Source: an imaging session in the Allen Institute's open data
# Deep visual cortex in an impatient mouse: a steady image code that stays stronger after a rewarded change

This mouse could not wait. She was supposed to lick when a flashing picture changed, and each early lick postponed the change. She cut short 1,111 of 1,199 trials this way. A picture meant to repeat between four and eleven times therefore flashed a median of 50 times, and once nearly 250 times, for just over three minutes.

Her impatience exposed slow behaviour in the cortex that short trials would hide. Excitatory cells deep in primary visual cortex kept reporting their preferred picture however long it was repeated, but their responses shrank over tens of seconds. That looks like ordinary adaptation. Yet the slow decline was evident only when the picture's arrival had earned water. After the 16 changes she missed, responses seemed to settle within a few seconds. Part of the apparent adaptation may be the afterglow of a reward and the arousal it brings.

## The circuit and the experiment

Primary visual cortex receives the eye's signals by way of the thalamus. Its excitatory cells select particular patterns, while inhibitory cells and arousal systems regulate how strongly they respond. The 93 excitatory cells studied here lay 375 µm below the surface, probably in upper layer 5 or at its border with layer 4. Layer 5 carries much of the cortex's output to other brain regions. The cells made the calcium indicator GCaMP6f and were imaged in one plane, 31 times a second.

The mouse, a 143-day-old female, was head-fixed and free to run on a disc. For an hour, one of eight natural images flashed for 250 ms every 750 ms. I call an unbroken series of one image a block. Occasionally a flash was omitted, 174 times in all. Five minutes of grey screen came before and after the task, and ten showings of a 30-second film ended the session. She had trained on other images and had seen this set in four earlier sessions, so it was recently learned.

There were 77 changes. She caught 56, missed 16 and received free water on five. She was partly guessing: after three seconds without licking, she licked at 81% of changes but also at 41% of plain repeats.

Two signals need to be kept apart. One comes from cell bodies, though some of these may be thick dendrites crossing the plane. The other comes from the neuropil, the surrounding mesh of axons and dendrites, which pools the activity of many neurons. Here the neuropil was about as bright as the cells, and with its light left in, 92 of 93 cells seemed to respond to the images. All cell results below have that shared light removed. A response is the percentage rise in fluorescence about 100 to 400 ms after a flash begins.

## 1. Each image has a small, stable group of cells

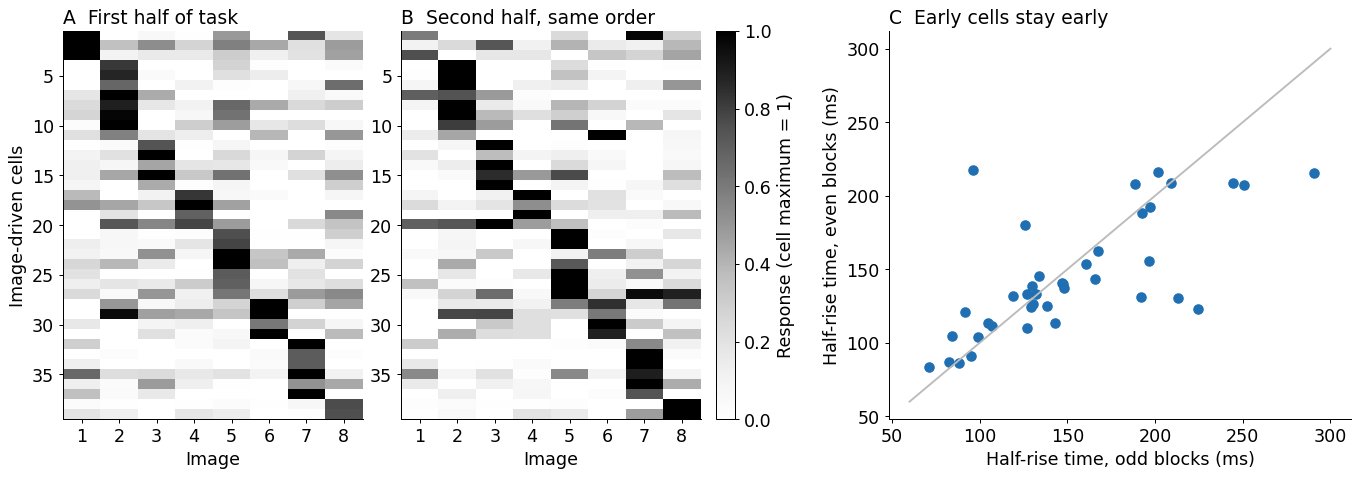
Thirty-nine cells (42%) responded consistently, by more than 2%, to at least one image. With shuffled timing, none did. The count ranged from 27 to 45 depending on how much neuropil light was removed, and approached 60 if responses of 1% were included. Of the 39, 29 passed the 2% mark for one image, nine for two and one for three, so each picture clearly recruited only three to nine cells. A cell's second-best image typically drew just over a third of its best response. Most responses were small. The median to a cell's best image was 3.6%, and only four cells exceeded 10%. Neighbouring cells were no more alike in their preferences than distant ones.

Preferences held through the hour (panels A and B). Thirty-three of the 39 cells had the same best image in both halves of the task, as did 27 of 33 cells picked from the first half alone. The pattern of responses across the eight images correlated at a median of 0.85 between halves. Interleaved blocks agreed about as well, so there was no detectable drift.

The population's response to a single flash identified the image 71% of the time in held-out blocks, where chance is 12.5%. A readout built on the first half hour still scored 69% in the second. A downstream area could therefore rely on fixed connections from these cells. The likely basis is that each cell receives inputs tuned to a particular local pattern, which only one or two of the pictures supply strongly.

## 2. Each cell responds with a repeatable delay

Information about the image appeared about 80 ms after flash onset. By about 110 ms, one imaging frame was enough to identify it 39% of the time. Individual cells reached half their peak between 73 and 225 ms, with a median of 133 ms. Early cells stayed early in separate sets of blocks (rank correlation 0.69; panel C above). Repetition did not slow them: the median shift between the first ten flashes and those after the thirtieth was 2 ms.

Some of this order may belong to the pictures. Cells tended to be early when their preferred image also drove the neuropil early (rank correlation 0.46). Those preferring the fastest image reached half their peak at a median of 90 ms, and those preferring the slowest at 185 ms, but these are the extremes of eight small groups whose differences could be chance (p = 0.1). Timing also varied across the imaged field, partly because the microscope scans it line by line, but the order survived removal of that gradient.

Each cell was timed on its own best image, so the order need not be a chain in which one cell excites the next. My guess is that pictures differ in how quickly they drive this patch of cortex, perhaps through local contrast, and that weakly driven cells take longer to reach threshold.

## 3. A change enlarges the response by half, and repetition never silences it

Image-driven cells responded by 7.6% when their image first appeared and by 3.9% to repeats from the sixth flash onward. That looks like a doubling, but each repeat rides on fading calcium from the flash before, which hides about one percentage point of its response. With that allowed for, a change drew about 1.5 times the response to a repeat, and was the larger in about three quarters of the cells. The neuropil showed a sharper contrast, 5.9% against 2.3%. A change mostly amplified the existing pattern: change and repeat responses correlated at 0.74 across cells and images, and fewer than ten further cells qualified as responsive on changes alone.

Even after more than 80 flashes, a full minute of the same picture, the cells responded by 3.1%. They still identified the image on 63% of those flashes, compared with 84% at a change.

The cells retained little trace of earlier blocks. Their response to a change depended neither on how long the previous picture had lasted nor on how long the new one had been absent, which ranged from 17 seconds to 18 minutes (both rank correlations near zero). The neuropil gave only a hint of larger responses after longer absences (0.20, p = 0.09).

This fits a process that sets in and recovers within seconds. Hu and colleagues (2021, PLoS Computational Biology) showed in a model that synapses which weaken briefly with use can account for both upper-layer responses and behaviour in this task. A new image arrives through rested synapses and so stands out. The same mechanism is plausible at this depth, although calcium imaging cannot locate it.

## 4. Responses stay enlarged after a rewarded change

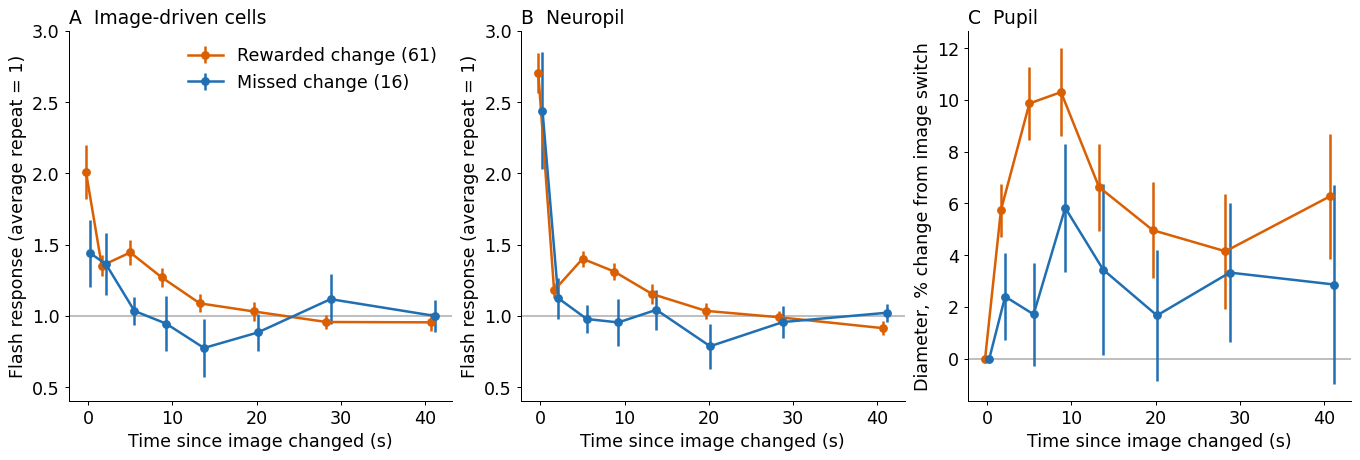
The figure follows flash responses after rewarded and missed changes, with standard errors. Each response is scaled to the average repeat of the same image, with no allowance for leftover calcium.

Between about 4 and 11 seconds after a rewarded change, the cells responded at 1.34 times the average. After a missed change they responded at 0.99 times (p = 0.014, or about 0.05 with cells chosen from other blocks). The neuropil agreed, at 1.36 against 0.95 (p < 0.001). The difference was not evident in the ten flashes preceding the change, when the cells stood at 0.95 and 0.88. It had also gone by about 25 seconds afterwards.

The enlargement faded with a time constant of about 13 seconds in the cells (95% interval 6 to 28) and 20 seconds in the neuropil (12 to 36). Cell responses fell from early to late in 37 of 42 long rewarded blocks, on average from 5.4% to 3.8%. After misses there was no detectable slow decline. Passive fatigue alone predicts the same decline in both cases, since the pictures repeat in the same way.

Arousal probably explains part of the effect. The pupil widened by about 10% after rewards and 3% after misses (panel C), although that difference was itself borderline (p = 0.06). The cells were also sensitive to the mouse's state in general, responding by 4.5% when she ran and 2.6% when she stood still. Allowing for pupil size, running, licking, gaze and tissue movement removed about 30% of the slow decline in the cells. It roughly halved the gap between rewards and misses, leaving a remainder that was inconclusive in the cells but still clear in the neuropil. The decline persisted on flashes with no licking nearby.

The evidence has limits. There were only 16 misses, and just nine began long blocks. Without the four strongest cells, the decline after rewards remained, but its difference from misses became uncertain. The mouse also chose which changes to answer, so water cannot be separated from drinking or from her engagement in the task. Some true slow adaptation may contribute; Chaloner and Cooke (2022, Frontiers in Cellular Neuroscience) found it over tens of seconds in this area.

Other work suggests a mechanism. Reward activates VIP interneurons across the cortex (Szadai and colleagues, 2022, eLife), and these cells release excitatory neurons from inhibition. In whisker cortex, recent reward boosts responses to the rewarded whisker in layer 5 but not layer 4, although VIP cells there carried only a general arousal signal and not that selective boost (Ramamurthy and colleagues, 2025, Nature Communications). My guess is that success here triggers a wave of neuromodulation and reduced inhibition that raises visual gain for 10 to 20 seconds. Neither interneurons nor neuromodulators were recorded.

## 5. After a missing flash, the mouse often licks as if the picture had changed

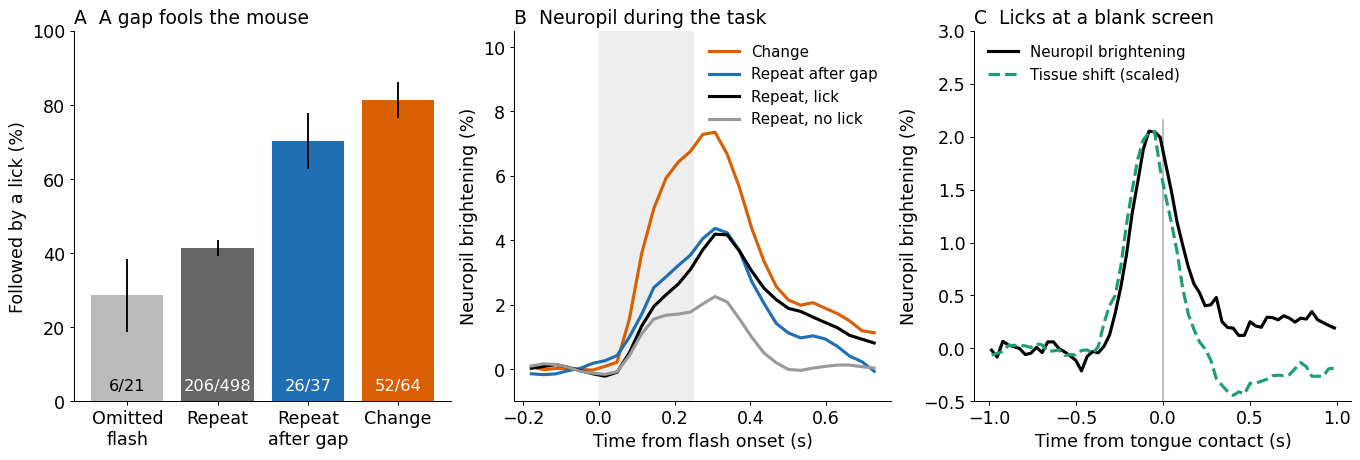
An omission drew almost no response from these cells. Only two of 93 brightened significantly during the gap, each by about 2%. This agrees with electrical recordings that found no distinct omission response in visual cortex (Nitzan and Buzsáki, 2025, Science Advances).

The flash after the gap, however, seemed to fool the mouse (panel A). After three seconds without licking, she licked at 70% of these unchanged pictures, much nearer her 81% for real changes than her 41% for ordinary repeats. She licked at only 29% of the omissions themselves. A larger sample, requiring just 1.5 seconds without licking, gave the same order: 61% after a gap, 35% for repeats and 17% for omissions. Hu and colleagues' model predicts this kind of error. An extra 750 ms of rest lets synapses partly recover, so an old picture arrives with some of the strength of a new one.

The neuropil did respond more after a gap (panel B). Within the first 160 ms, it brightened by 2.0%, against 1.3% for an ordinary repeat and 3.4% for a change. But about half of that advantage was a head start, a rise already under way before the picture's signal could arrive. The remainder was unreliable when she did not lick.

The cell bodies supported the model only weakly. Their apparent response rose from 3.9% to 5.7%, but much of the increase arose because calcium from the previous flash had had longer to clear. With that allowed for, they gained about 12% (95% interval −7% to 32%). The effect of a gap is thus clear in the behaviour, modest in the pooled signal, and unproven in these deep cells.

## 6. Response size says little about the decision to lick

If the mouse simply licked whenever this patch of cortex responded strongly, her false alarms should follow large responses. At first sight they did. Repeats followed by a lick evoked 3.9% in the cells against 3.1% without a lick, and 3.0% against 1.7% in the neuropil.

But licking brightened the tissue even without a picture. In 99 lick bouts made at a blank screen, the neuropil rose by 2.1%, about as much as for a repeated picture (panel C above). The rise peaked roughly 100 ms before the tongue touched the spout, as she braked on the disc, and it closely tracked a physical shift of the brain. Movement of the tissue through the focal plane is the likeliest cause, although real motor-related input may contribute. Because it precedes the recorded lick, this signal could easily pass for a decision.

The first 160 ms of the response, before most of that movement, barely predicted licking. It ranked a lick flash above a no-lick flash 52% of the time in the cells and 56% in the neuropil, where chance is 50%. Early neuropil responses differed more than twofold among the eight images, yet all eight drew false alarms at similar rates, 28% to 38%. Missed changes evoked as large an early neuropil response as rewarded ones, 2.7 against 2.5 times the average repeat. The cells responded somewhat less on misses, but not reliably so (p = 0.18).

The change signal therefore reached this cortex even on misses, and she may well have seen many of them. Five of the 16 came with a lick just too early or too late to count. She was running at five of the others and stopped abruptly at four, something she did at only 10% of repeats without a lick. My guess is that her errors arose mainly in other cells or further downstream, where visual evidence meets a strong urge to lick.

## 7. Cells that ignore the task can respond strongly to a film

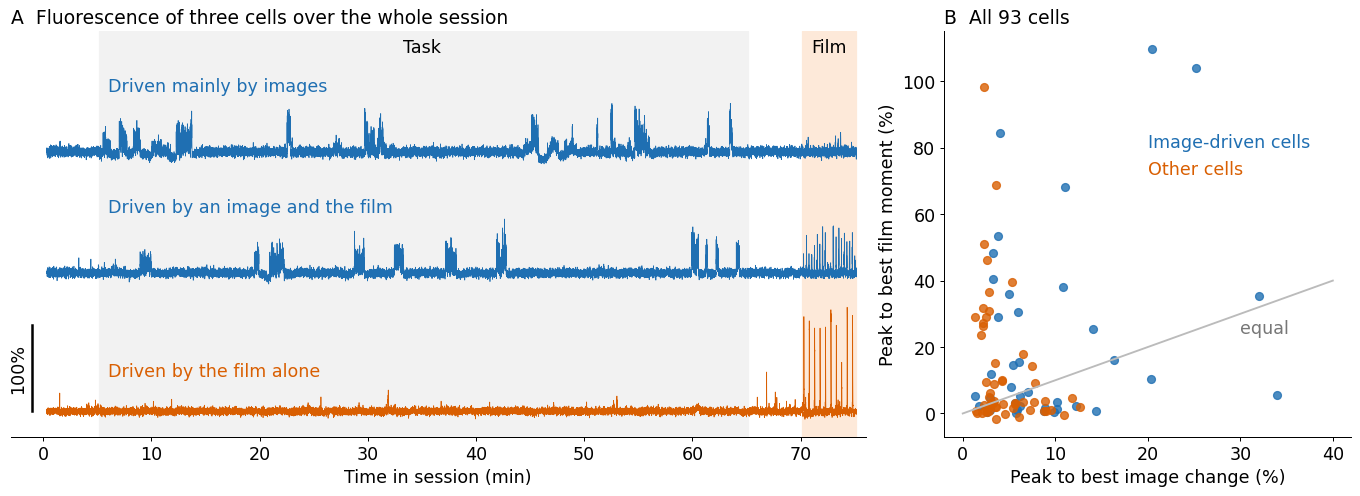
Many cells that looked unresponsive for an hour came alive during the film. Forty-six cells followed it reliably, meaning that their activity correlated above 0.2 between showings, and 24 exceeded 0.5. Half of the 46 were not image-driven. A cell's response to the images hardly predicted its reliability in the film (rank correlation 0.13).

Twenty-six cells brightened by more than 20% at their best moment in the film, measured on held-out showings. Only five did so at their best image change. Six cells produced no large calcium transient, one above 25%, during the entire task, then produced 5 to 12 each in five minutes of film. The most striking nearly doubled its fluorescence at the same scene, and responded on all ten showings (panel A, bottom).

The film did not lift every cell. The median peak was about 4.5% for both kinds of stimulus, and some image-driven cells barely responded to it (panel B). The mouse also ran much faster during the film, 31 against 5 cm/s, and her pupil was wider. Large transients were more frequent than in the task, about 1.1 against 0.7 per cell per minute, but at matched pupil size the rates were nearly equal, 1.0 against 0.9. Arousal may therefore account for the overall rise, but it cannot readily explain why different cells fire at different, repeatable scenes.

The simplest explanation is narrow tuning. A film offers motion and many more patterns than eight still pictures, so more cells meet something that suits them. Familiarity may also have thinned the image responses, as Garrett and colleagues (2020, eLife) reported for the upper layers, but one session cannot test that.

## What this adds up to

In this one mouse, deep excitatory cells in visual cortex kept what they signalled largely separate from how strongly they signalled it. Which cells responded depended on the picture, and both their preferences and their timing were repeatable across the hour. Their strength was flexible. It grew by about half at a change, rose with running, and stayed about a third above average for several seconds after a rewarded change before fading.

The last effect is the least expected and the most in need of replication. In this task a new picture and a drop of water usually arrive together, so a fading response to the picture and a fading response to success look alike. Giving water in the middle of a long block, with no change of image, would tell them apart.

